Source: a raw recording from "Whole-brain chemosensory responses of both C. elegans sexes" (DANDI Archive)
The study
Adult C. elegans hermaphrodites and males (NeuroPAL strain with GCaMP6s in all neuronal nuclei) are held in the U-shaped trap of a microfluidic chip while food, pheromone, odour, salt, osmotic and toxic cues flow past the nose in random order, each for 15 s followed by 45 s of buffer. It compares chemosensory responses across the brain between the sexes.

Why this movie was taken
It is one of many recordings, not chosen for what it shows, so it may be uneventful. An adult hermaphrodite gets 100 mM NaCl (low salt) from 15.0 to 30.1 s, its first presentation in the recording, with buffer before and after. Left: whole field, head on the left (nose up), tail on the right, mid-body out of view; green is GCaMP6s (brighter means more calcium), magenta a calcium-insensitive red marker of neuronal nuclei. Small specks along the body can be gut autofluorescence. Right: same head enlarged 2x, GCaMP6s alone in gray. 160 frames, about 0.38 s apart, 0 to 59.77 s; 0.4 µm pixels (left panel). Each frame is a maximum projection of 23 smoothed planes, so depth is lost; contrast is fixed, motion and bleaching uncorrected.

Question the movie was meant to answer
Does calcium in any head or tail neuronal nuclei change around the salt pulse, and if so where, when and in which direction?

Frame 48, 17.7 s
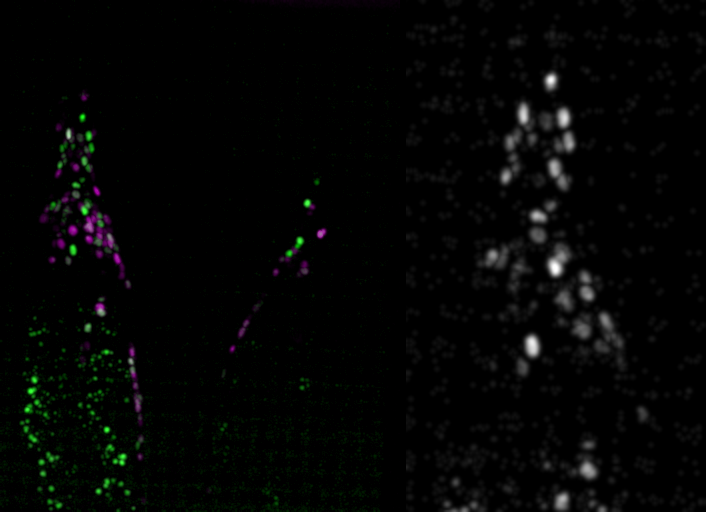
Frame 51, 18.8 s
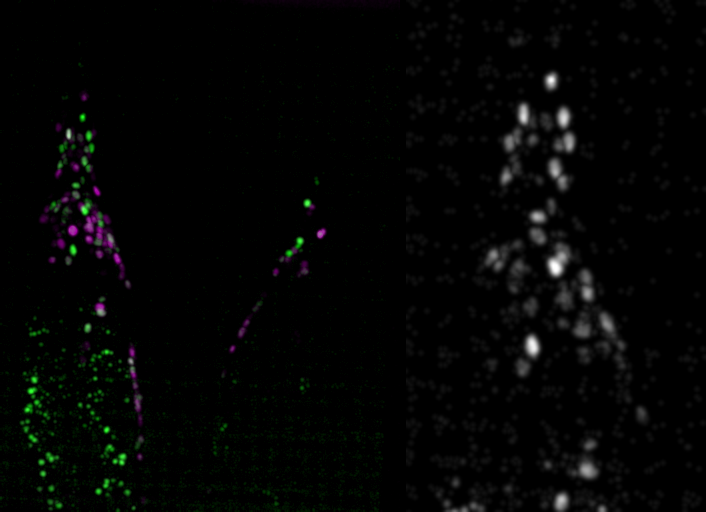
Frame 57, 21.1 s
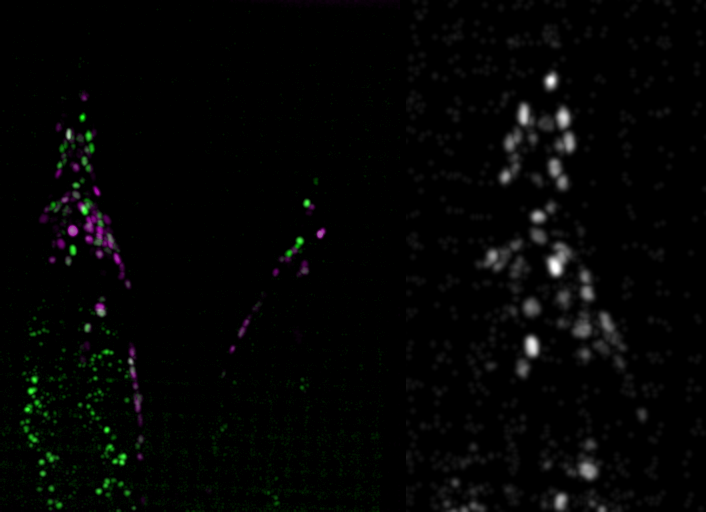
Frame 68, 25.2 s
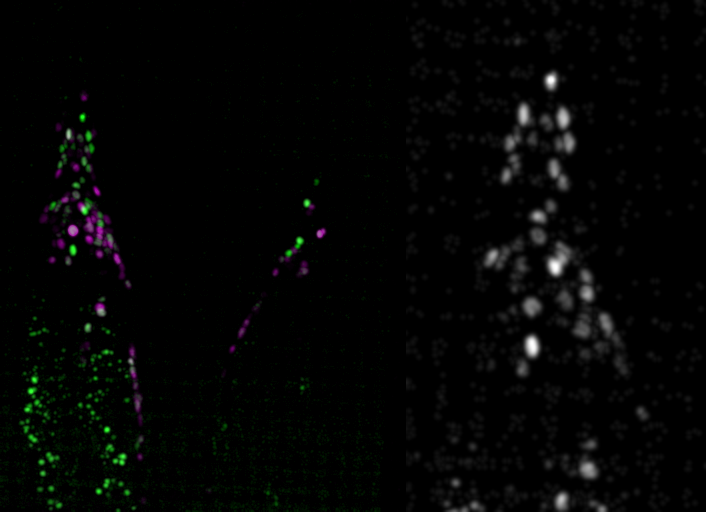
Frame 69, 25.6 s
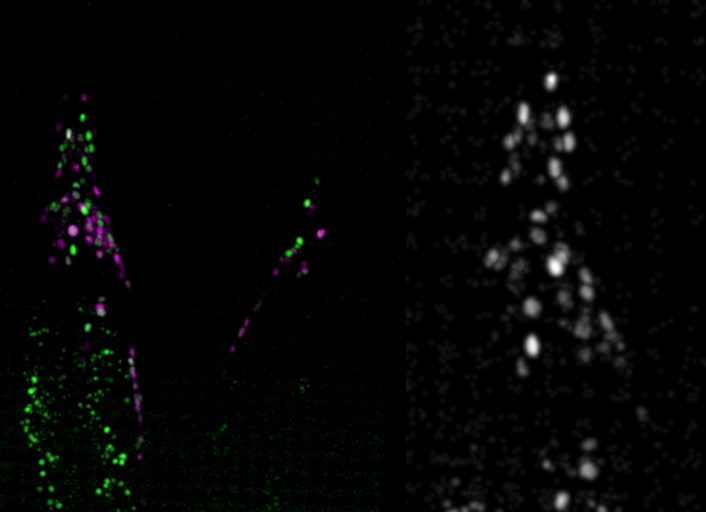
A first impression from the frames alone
Supposedly calcium-insensitive marker rises and falls with the salt pulse in step with GCaMP6s. Frames and notes: the nucleus is almost absent in GCaMP6s before salt, appears from about 17.7 s, holds a plateau to about 30 s and is near background by 35 s. Its marker follows the same rise, plateau, dip and fall, at least fivefold at the rim, while most neighbours stay level and the head hardly moves sideways. Established: a calcium-insensitive red protein should not track a stimulus. Inference: either a very local depth shift occurs with salt, or the channel shown as the marker carries calcium signal through crosstalk, another NeuroPAL fluorophore or swapped channels. In the last case the marker view would hold the real salt response and the gray view a weak leak of it.

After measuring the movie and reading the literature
The "calcium-insensitive" marker channel carries calcium signal
In these worm-brain movies, the colour labelled as a steady red marker brightens and dims with the cue, usually more than the colour labelled as the calcium sensor, so the two channels were probably swapped or mislabelled somewhere between microscope and movie.

Untested first: I could not see single planes, the raw file's wavelengths, or the source paper. What follows shows that the marker channel changes with the cue; why it does so is inferred.

When salt reaches the nose, a large posterior head nucleus brightens in the colour described as a calcium-insensitive marker, reaching the display ceiling from 18.0 to 35.3 s and then relaxing. Two other nuclei rise about 3.6-fold and 2.4-fold and one falls, with onsets 2-3 s after the valve time and recovery over seconds. The head moves half a pixel or less. Static protein should not do this.

Which channel then holds the calcium? The fair test compares both colours in the same nucleus where neither is clipped. In six worms, 35 head nuclei qualified and 13 changed clearly. Magenta had the larger range in 11, green in none, with 2 ties; median slope of green on magenta was 0.41. Leak from a calcium channel called green would give a slope above 1, movement about 1. The main movie supplies only one of these 13. In a looser test, 17 of 129 bright green nuclei had cue-locked magenta and none cue-locked green, while an artificial 50% green rise was found in 128; some of those windows may join neighbours.

Several measurements go the other way. Green is not flat: without excluding clipping, cue-locked counts in shared nuclei are 16 magenta and 11 green of 89, and green had the larger range in 14 against 30 for magenta. Most of those 14 have clipped magenta, as does the falling nucleus, whose green drops more. Tail nuclei are mixed, median slope 0.98, as motion would give. A steady green nucleus beside C is a neighbour, not C itself.

The maximum projection matters. It can lay nuclei of different depth over one another, and matched footprints do not exclude this. The fixed ceiling hides A's peak. Neither creates the rises in B and C.

I conclude that magenta carries calcium (about 88%), most simply because channels or labels were exchanged (about 70%), in the deposit or in movie-making. The record cannot say: excitation is 0, indicator blank. Photoconverted GCaMP (PMC4575167) is the nearest published case, but there green responds more.

So some head nuclei do respond to salt, at least three up and one down. Opposite signs would suit ASEL and ASER, but no cell was identified. This is probably a labelling fault, not biology; the gray panels in these six movies should not be read as calcium until channel order is checked.

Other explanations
1. Local depth shift or motion with salt. About 4%. Against: 0.5 px or less in the main head; rises and a fall among near neighbours; slope 0.41 rather than 1 in head nuclei. For: planes not available; other movies' heads do shift by 1.2-6.2 px, and tail slopes near 1 look like motion, so some changes there are motion.
2. Green is GCaMP6s and leaks into magenta. About 5%. Against: predicts larger fractional change in green; 0 of 13 dynamic unclipped head nuclei. For: A and D, both clipped in magenta.
3. Calcium-sensitive red GCaMP made by photoconversion (PMC4575167). About 3%. Against: there unconverted green responds more (220% v 90% for GCaMP3).
4. Other mislabelling: displayed green is another NeuroPAL fluorophore, or both channels are mixtures with magenta holding most calcium. About 18%. Fits the residual green changes; not separable from a plain swap here.
5. Clipping or scaling. Real at A and partly D, but cannot create the rises of B and C. Under 1%.

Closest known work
PMC4575167 (opened, passages), nearest: GCaMP3/5G/6s converted by blue-green light become red and keep calcium sensitivity. Same: calcium signal in a red channel. Differs: there green responds more strongly than red; here the channel called red usually changes more.

PMC11228852 (opened, passages): NeuroPAL with GCaMP6s, neurons segmented on tagRFP-T. Same kind of fluorophore set; another strain; no swap reported in passages read.

PMC6333676 (opened, passages): ASEL activated by NaCl increase, ASER by decrease. Same: opposite-sign salt responses. Differs: identified cells.

PMC8429449: search result only, ASE and ASH calcium imaging.

Left as new: nothing biological; only a likely labelling fault in this set of movies or their source files.

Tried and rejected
Motion by registration, gut-pattern correlation and annulus sums: no support in the main head. Fractional ranges over all nuclei: 13 magenta-bright and 1 green-bright 'green-only' cases. Of the 12 rechecked, 7 have dim green (mean under 1), two have magenta clipped in over 90% of frames, and four with green mean over 1 and unclipped magenta remain ((312,207) main; (89,201) 450 mM salt; (79,167) and (97,164) food), all at tail positions; unexplained. Wide-window bright-green test: kept as secondary because it can pair neighbours. Claim that C's own green was constant: withdrawn. Gut autofluorescence: undecided. Cell identity: not attempted. Plane-by-plane tracking, raw metadata, deposited traces: not available.

